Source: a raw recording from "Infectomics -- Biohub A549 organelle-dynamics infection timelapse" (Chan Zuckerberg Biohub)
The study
Live human A549 lung adenocarcinoma cells carrying fluorescent reporters are imaged in 3D on Mantis, a combined label-free and light-sheet microscope, in three conditions: uninfected, dengue virus (MOI 5) and Zika virus (MOI 5), 81 fields each.

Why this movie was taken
It is one of many fields collected to follow cell organisation over time; it was not chosen for what it shows and may be uneventful. This well received dengue virus at MOI 5. Left: fluorescence, green = CAAX-mScarlet (plasma membrane), magenta = H2B-IFP (nucleus). Right: label-free phase of the same field, one plane. No channel reports which cells are infected. There are 11 frames, 120 min apart, from 5 to 25 h after infection (taking the archive's 'hours post perturbation' as the first frame); 0.260 µm per pixel. The fluorescence is a projection that may not span the whole cell depth, shown with gamma 0.7 and fixed contrast; the brightest parts can saturate. Bleaching, drift and focus are uncorrected. Fields from one well can overlap, so they are not independent replicates.

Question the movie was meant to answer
What, if anything, changes in the cells' shape, membrane, nuclei and phase texture over this period, and does it differ from uninfected fields?

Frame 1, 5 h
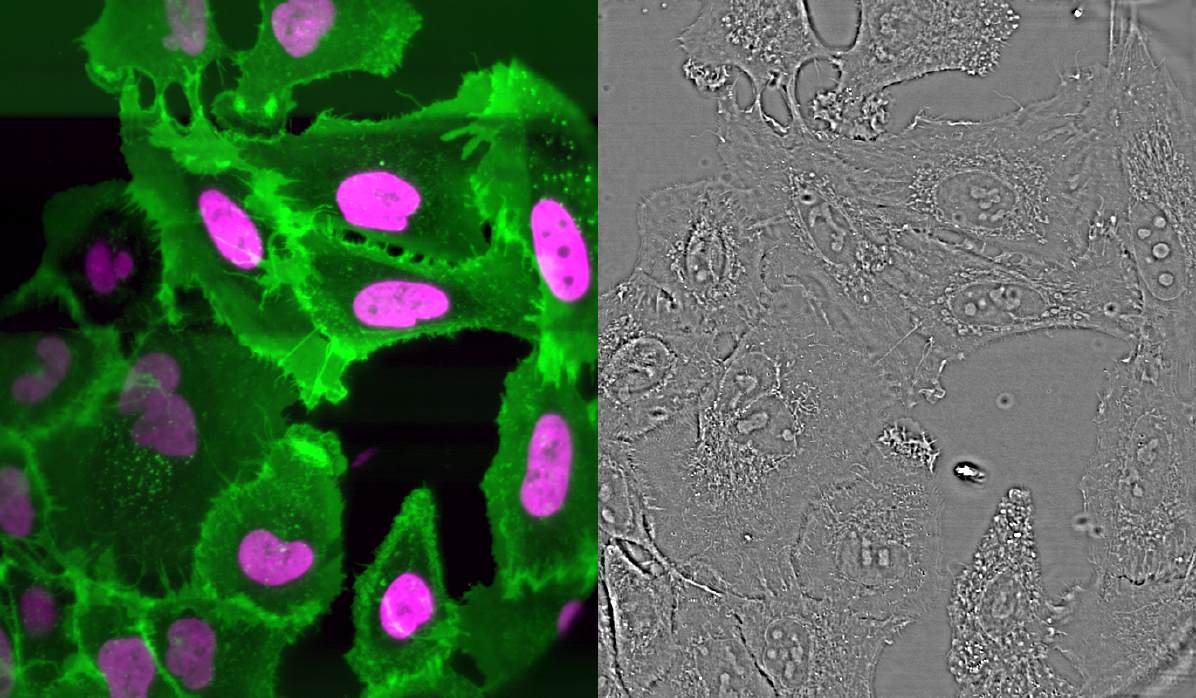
These are A549 cells, an epithelial line from lung adenocarcinoma, which crawl and divide while forming loose contacts with neighbours. CAAX-mScarlet is lipid-anchored to the inner face of the plasma membrane and some internal vesicles; H2B-IFP sits in chromatin. From other work, dengue enters by endocytosis, translates its RNA at the ER and replicates in ER-derived membrane pockets around the nucleus, usually releasing progeny from roughly 12 h onward. The movie asks whether that hidden programme alters cell shape, membrane, nuclei or cytoplasm.

At 5 h most cells are flat, spread and well attached, leaving open substrate between them. They extend fine spikes from their edges, and the two central neighbours meet through interdigitating protrusions with small gaps between them, so the sheet is not sealed. CAAX brightens where margins ruffle or overlap, and its scattered puncta are probably endosomes. Nuclei are in interphase, with nucleoli excluding H2B and visible in phase; one broad cell has a lobed or multiple nucleus, common in this line. Granular organelles gather around nuclei, while a narrow tapered cell is granular throughout, perhaps because it is thicker or stressed. Reporter levels vary between cells, which probably reflects expression. Nothing here identifies infected cells.

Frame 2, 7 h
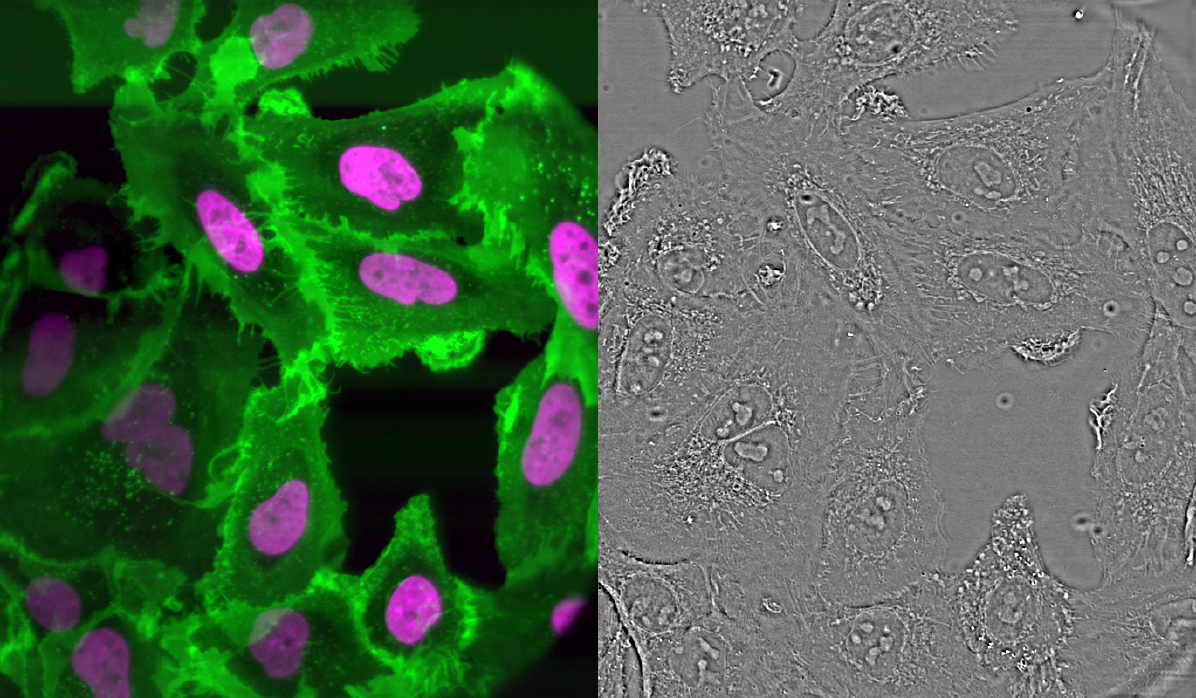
The cells are behaving as motile epithelial cells, exploring open substrate and building contacts. The two central neighbours have closed most of the gaps between them, their margins now meeting along a nearly continuous CAAX-rich seam; probably actin-driven protrusions overlapped and cadherin adhesions then held them, though neither is labelled. The lower of the pair has pushed its free edge into the open space and raised a thick ruffle, dense in both CAAX and phase, as expected where Rac and Arp2/3 fold membrane upward. Similar ruffles appear on other free edges. The rounder cell below has elongated to reach this pair, and its indented nucleus has become a smooth oval, probably as cytoskeletal forces on it shifted.

The granular tapered cell has shortened and broadened against its neighbours, so it is still attached and active. A phase line now separates the lobes in the broad cell, favouring paired nuclei or a deep fold. No nucleus shows mitosis or condensation, and nothing here is specific to dengue.

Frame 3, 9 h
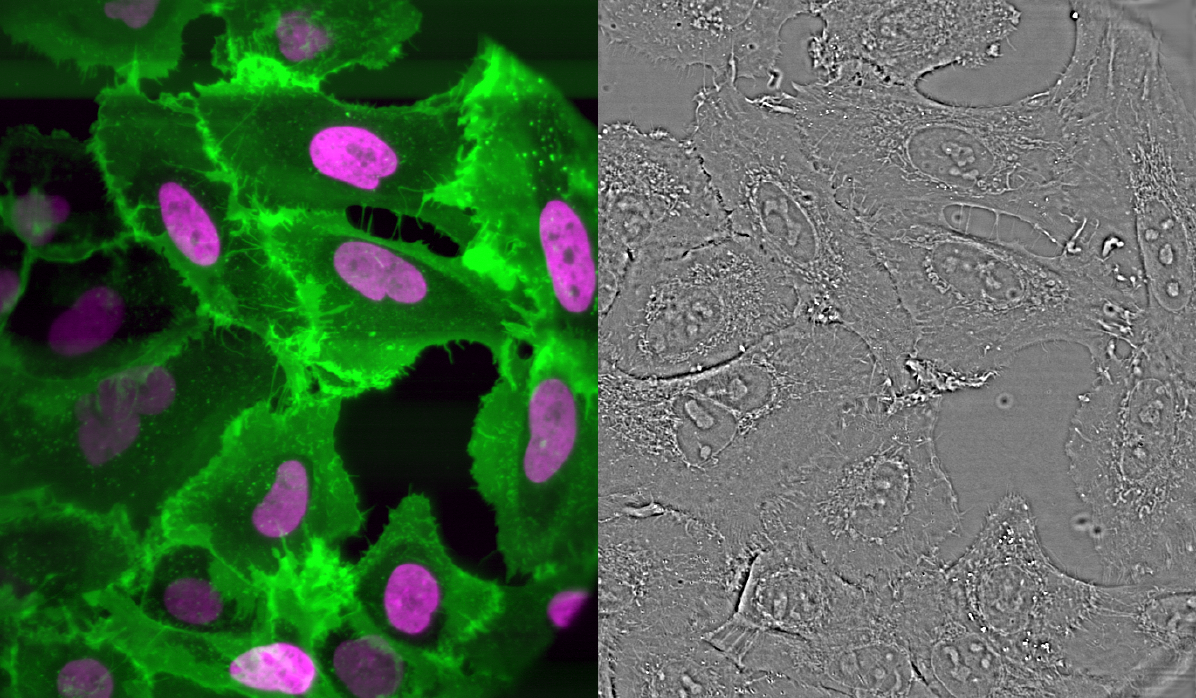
The contact between the two central neighbours has partly given way, so the cells are remodelling their junctions rather than sealing into a sheet. A slit now exposes substrate along their shared border, crossed by thin CAAX-positive strands. These are probably tethers left where adhesions held while the margins retracted, and they weaken my earlier suggestion of a securely adherent seam. The lower cell has lost its thick ruffle and its free edge is now a smooth concave arc, as expected when contractility dominates over protrusion. Dense membrane folds persist where it meets the cell below, which has widened and whose nucleus has bent.

The tapered cell has spread further and looks less granular, favouring thickness over lasting injury. The broad cell's two outlined nuclei in phase support binucleation. A strongly H2B-positive nucleus near the lower edge cannot be traced across two hours. No nucleus is mitotic or condensed, and such remodelling also occurs in uninfected epithelial cells.

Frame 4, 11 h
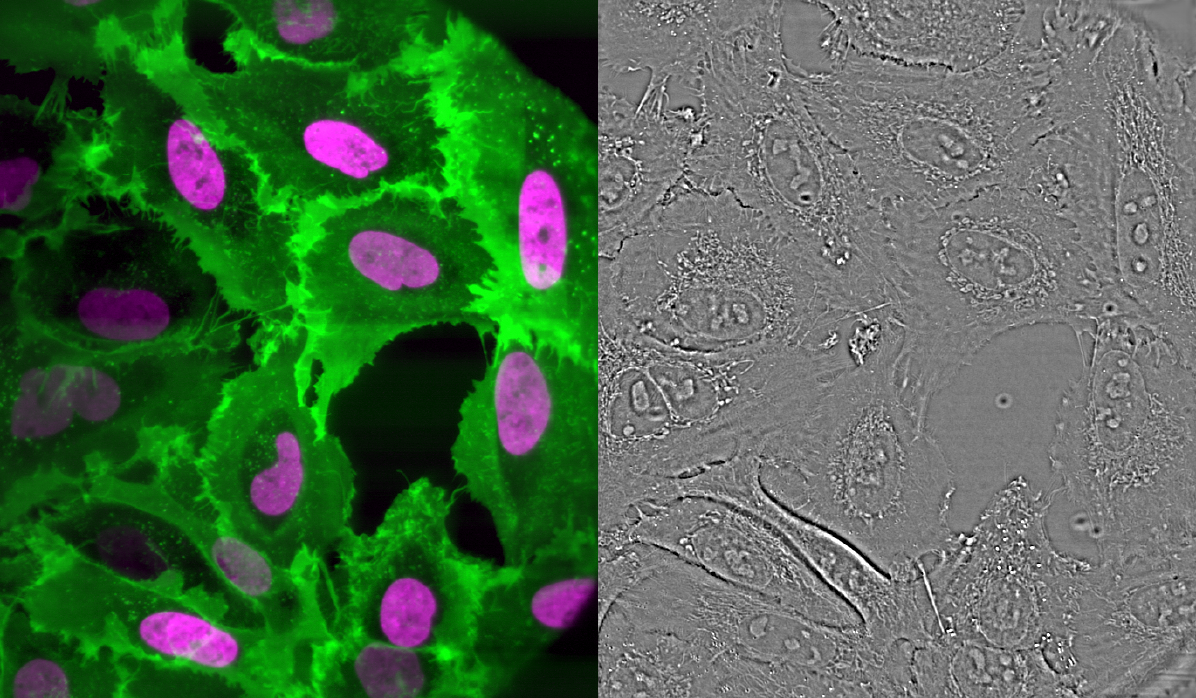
The two central neighbours have re-formed their contact: the slit is gone, and their margins now overlap along a jagged CAAX-rich border. The tethers seen at 9 h therefore marked a temporary opening, not lasting separation, and probably helped draw the edges back together, though two-hour gaps hide the steps. The lower cell has become more compact, its granular organelles forming a clearer ring around the nucleus. It has pulled in most of the folds toward the cell below but keeps a narrow, pointed CAAX-rich extension there, probably a retracting or newly exploring edge.

The cell below has a more sharply bent nucleus, narrowed at one end, which fits mechanical squeezing by its cytoskeleton or neighbours; its chromatin is not condensed. In the lower left, two elongated cells now have strong phase edges, suggesting thicker, steeper margins; the narrower one may have crawled in. The line between the broad cell's nuclei again favours binucleation.

Dengue replication could reshape perinuclear ER by now, but a granular ring also accompanies ordinary changes in spreading.

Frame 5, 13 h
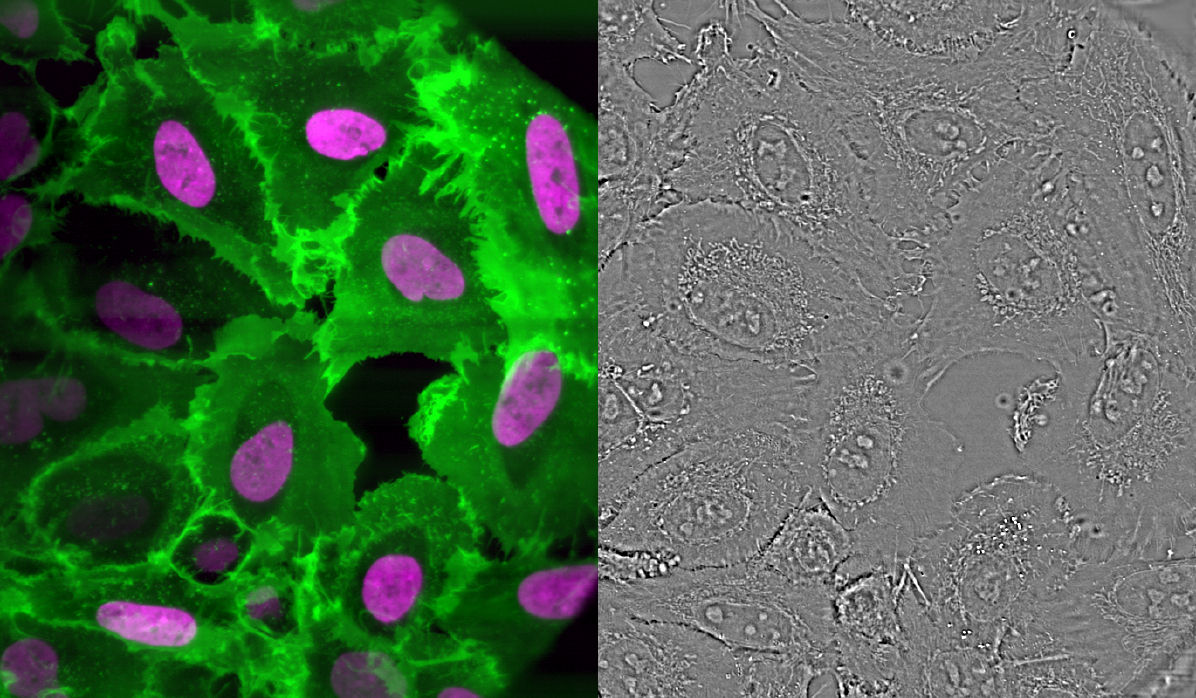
The cells are closing the open substrate by spreading into it from several sides, so they remain motile at 13 h. The cell on the gap's far side has pushed out a lamella ending in a folded, CAAX-rich ruffle, also dense in phase, probably built by branched actin. The cell with the bent nucleus has flattened and broadened, and its nucleus is a smooth oval again; this reversal supports mechanical deformation over nuclear damage. Where the central pair meets other neighbours, tangled membrane and small holes show that junctions are still being rearranged.

In the lower left, the narrow cell has been replaced by two compact cells with small nuclei. They are probably daughters of a division completed between frames, although mitosis was not captured and migration or rounding of separate cells remains possible. Its neighbour has flattened, losing its steep phase edges. If division occurred, that cell could still cycle, but its infection status is unknown. Perinuclear granules vary with spreading and show no dengue-specific pattern.

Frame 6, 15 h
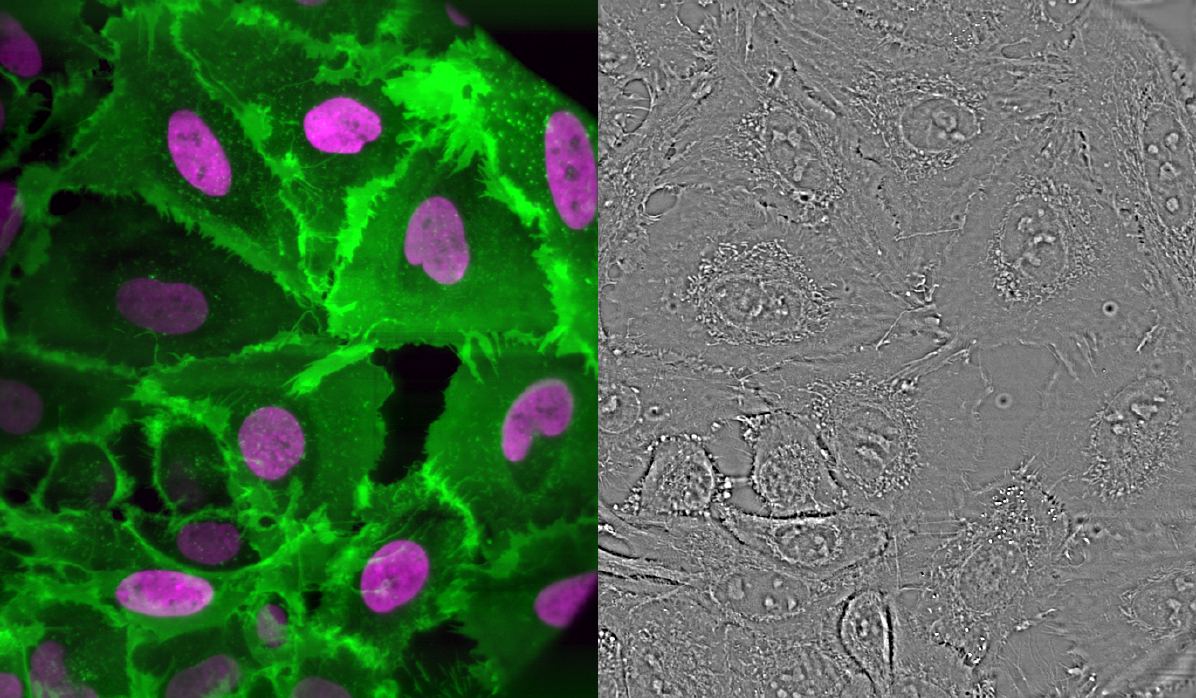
The cells around the central gap keep narrowing it by spreading from both sides, leaving only a slit of open substrate. The cell on the far side has flattened its folded ruffle into a smooth lamella, so that ruffle was probably a temporary stage of protrusion. Its nucleus, oval at 13 h, is now deeply indented, again probably from cytoskeletal force, since its chromatin is not condensed. The junctional tangle above has resolved into straighter CAAX-rich borders with most of the holes closed.

In the lower left, the flat, weakly H2B-positive cell has been replaced by two compact cells with similarly faint H2B, steep phase edges and a thin strand between them. It probably divided between frames; the strand could be a midbody bridge or merely a retraction fibre. Of the earlier compact pair, one has spread and the other remains narrow.

Active spreading and probable division at 15 h argue against widespread injury, but individual infection remains unknown.

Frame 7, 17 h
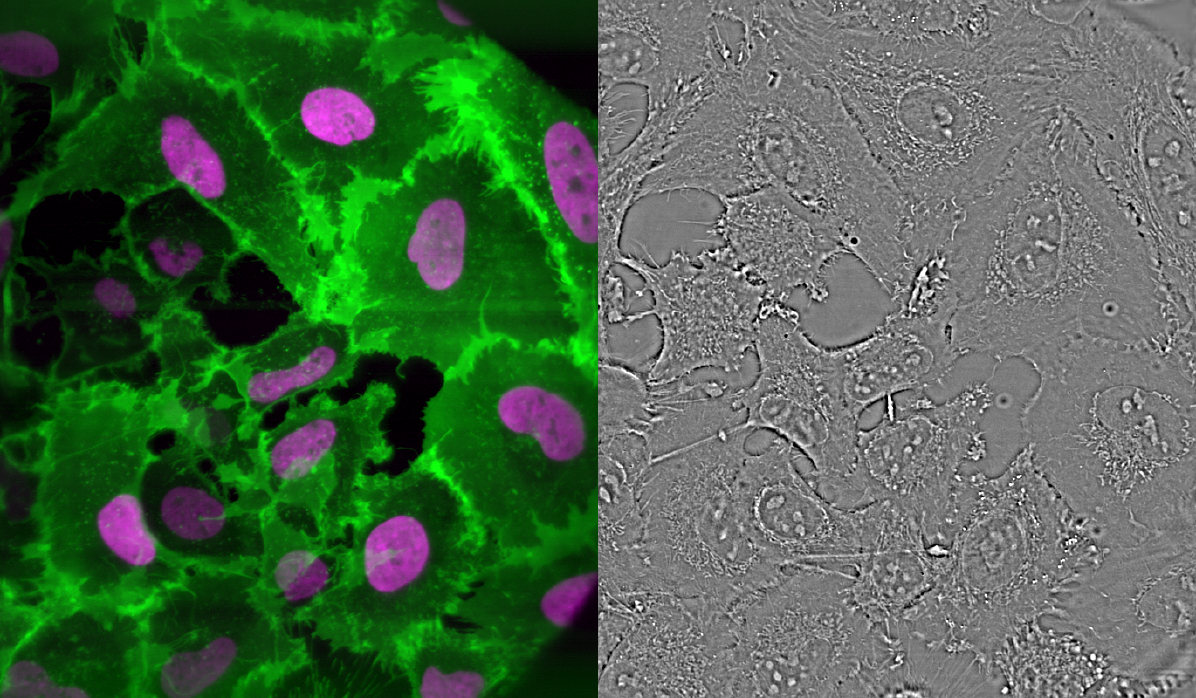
Two large cells have probably divided between frames, and their retraction has reopened the layer. The broad, flat cell with a perinuclear granular ring and faint H2B is replaced by two smaller cells with similarly faint, small nuclei. Open substrate now occupies much of its former territory. The cell that was closing the central gap is likewise replaced by two compact cells with matching H2B, separated by a narrow cleft. Mitotic rounding would withdraw each mother's margins, and the daughters have not yet respread. One faint nucleus is crescent-shaped, perhaps still reshaping after mitosis, though damage cannot be excluded. Migration into spaces left by retracting cells is a less likely alternative.

In the lower left, the narrow presumed daughter has spread and its nucleus has enlarged, supporting the earlier division. A strongly H2B-positive nucleus has become concave where it abuts a rounder neighbour, probably from compression.

These gaps therefore need not signal viral cytopathic damage; apparent proliferation continues, but infection status remains unknown.

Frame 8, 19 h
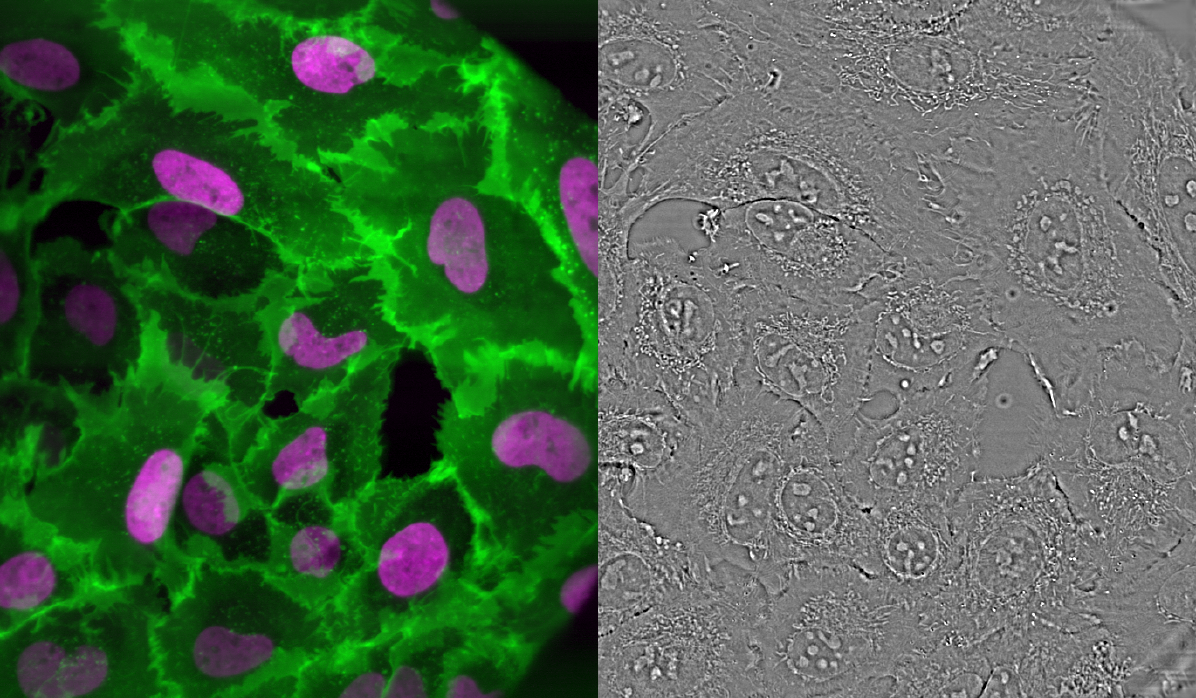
The presumed daughter cells are respreading and closing the layer, which supports the earlier reading that the 17 h gaps followed division rather than viral damage. Both weakly H2B-positive cells have flattened, and lamellae now cover the substrate between them. Their nuclei have enlarged, as expected when chromatin decondenses and nuclei import protein in early G1. The crescent-shaped nucleus is now a fuller wedge pressed along a neighbour's margin, with clear nucleoli in phase, so its earlier form was reversible and probably not degenerative.

The two central daughters have spread together, reducing their cleft to a small hole; the branched gap beside them is now a single slot. The upper daughter's nucleus has bent sharply, probably from cytoskeletal pulling or crowding, without condensed chromatin. In the lower left, the nucleus that was concave against its neighbour is a smooth oval again, which supports compression.

At 19 h, when infected cells could be releasing progeny, adhesion and spreading persist here. Individual infection remains unknown.

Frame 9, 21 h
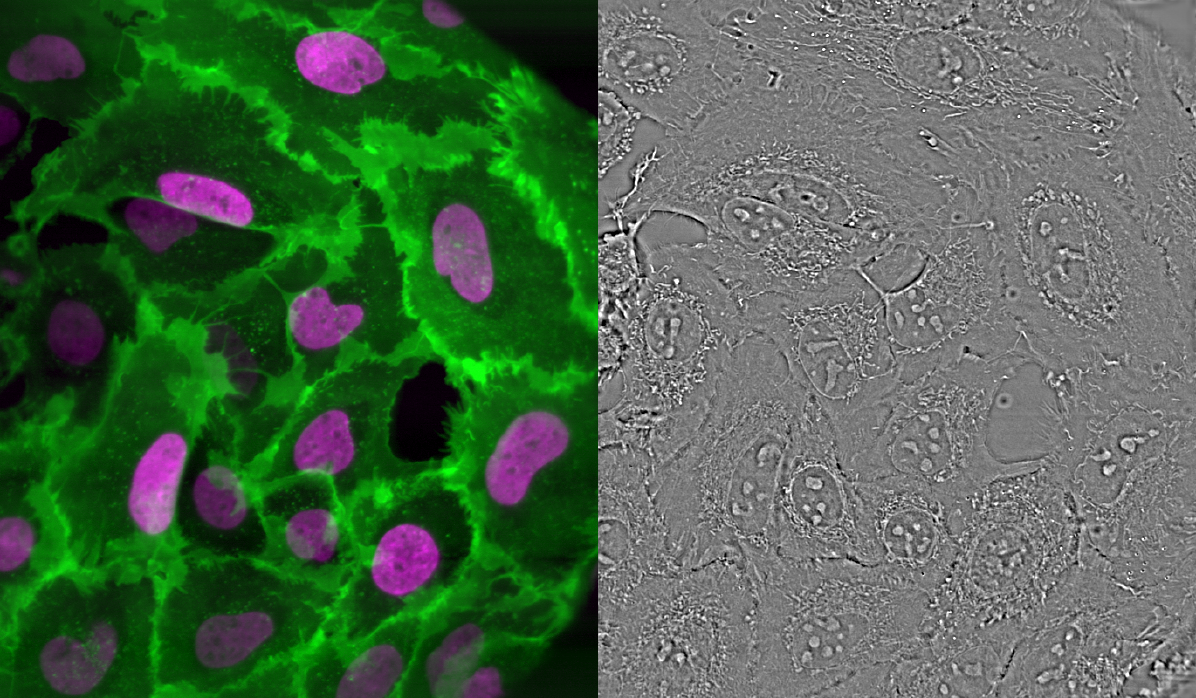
The cells continue to respread and tidy their contacts, further supporting recovery after probable division. The two central daughters have closed the small hole between them. The lower daughter's nucleus is fuller, and the upper one's sharply bent nucleus has relaxed into a compact, notched form with clear nucleoli, so that bend was reversible like the earlier ones.

Their larger neighbour has drawn its ragged, overlapping lamella into a more sharply defined CAAX-rich border. A thin strand spanning that boundary is probably a retraction fibre. The remaining slot has shortened. One daughter faces it with a smooth concave edge, probably under contractile tension, while the cell opposite still extends spikes.

At the left edge, cells have withdrawn, exposing substrate and leaving branched strands; the granular cell there has steep phase edges and looks thicker. Small, faint nuclei nearby could mean another division, but the field edge cuts them off, and virus-induced retraction cannot be excluded.

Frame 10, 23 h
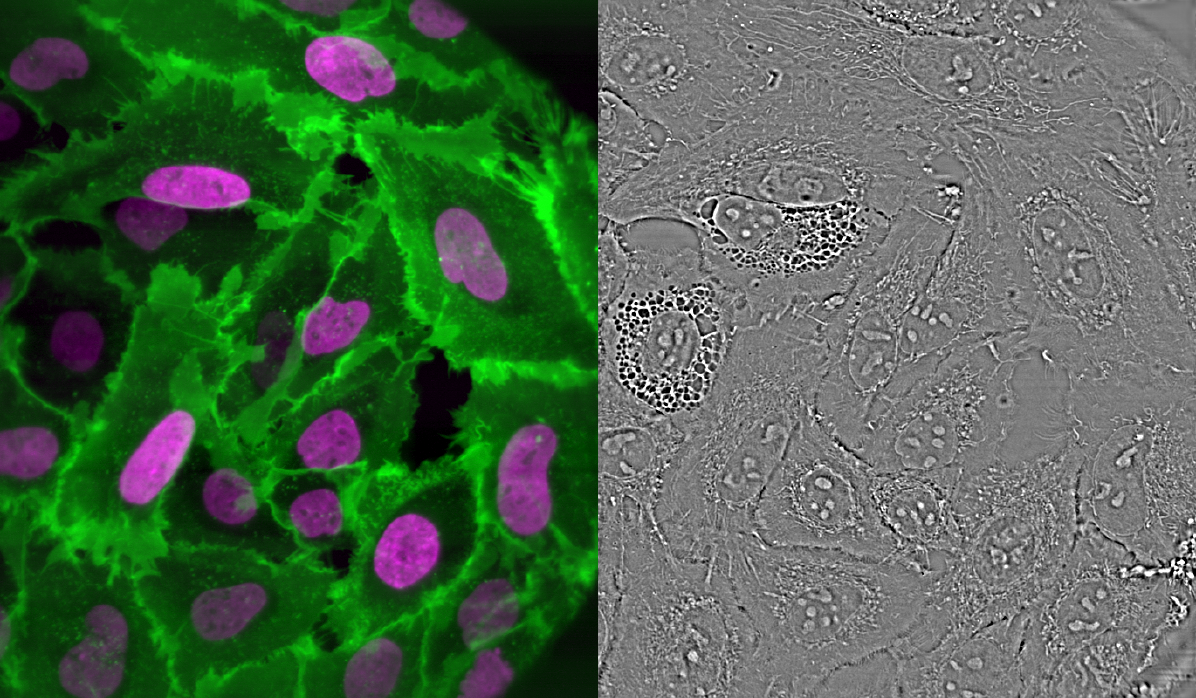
Two cells with weak H2B, most likely the sisters of the division presumed at 17 h, have become heavily vacuolated, the first marked change in cytoplasmic texture. At 21 h both had fine perinuclear granules; now closely packed compartments, roughly 1-3 µm across, fill the cytoplasm around their nuclei in phase. Onset took less than one two-hour interval. Their interiors have the opposite phase contrast to nucleoli, so they are probably watery, which argues against lipid droplets. CAAX does not clearly outline them, so swollen ER or endolysosomes are likelier than macropinosomes. In other work, Zika virus causes ER-derived vacuoles (PMC6971992), but stress from other causes can too. Both nuclei keep their nucleoli and uncondensed chromatin, and the cells remain spread, so this is not yet overt death.

Their neighbours keep ordinary granules and continue remodelling: the cell with very faint H2B has sent a long lamella alongside the upper central cell, closing the slit in phase, while a small hole has opened at the junction ahead of it. Three uninfected fields show no such foam up to this time, but they come from one well. In another study every A549 cell was dengue-infected at 28 h without obvious shape change (PMC3966871), so the cell-to-cell difference need not mean uneven infection.

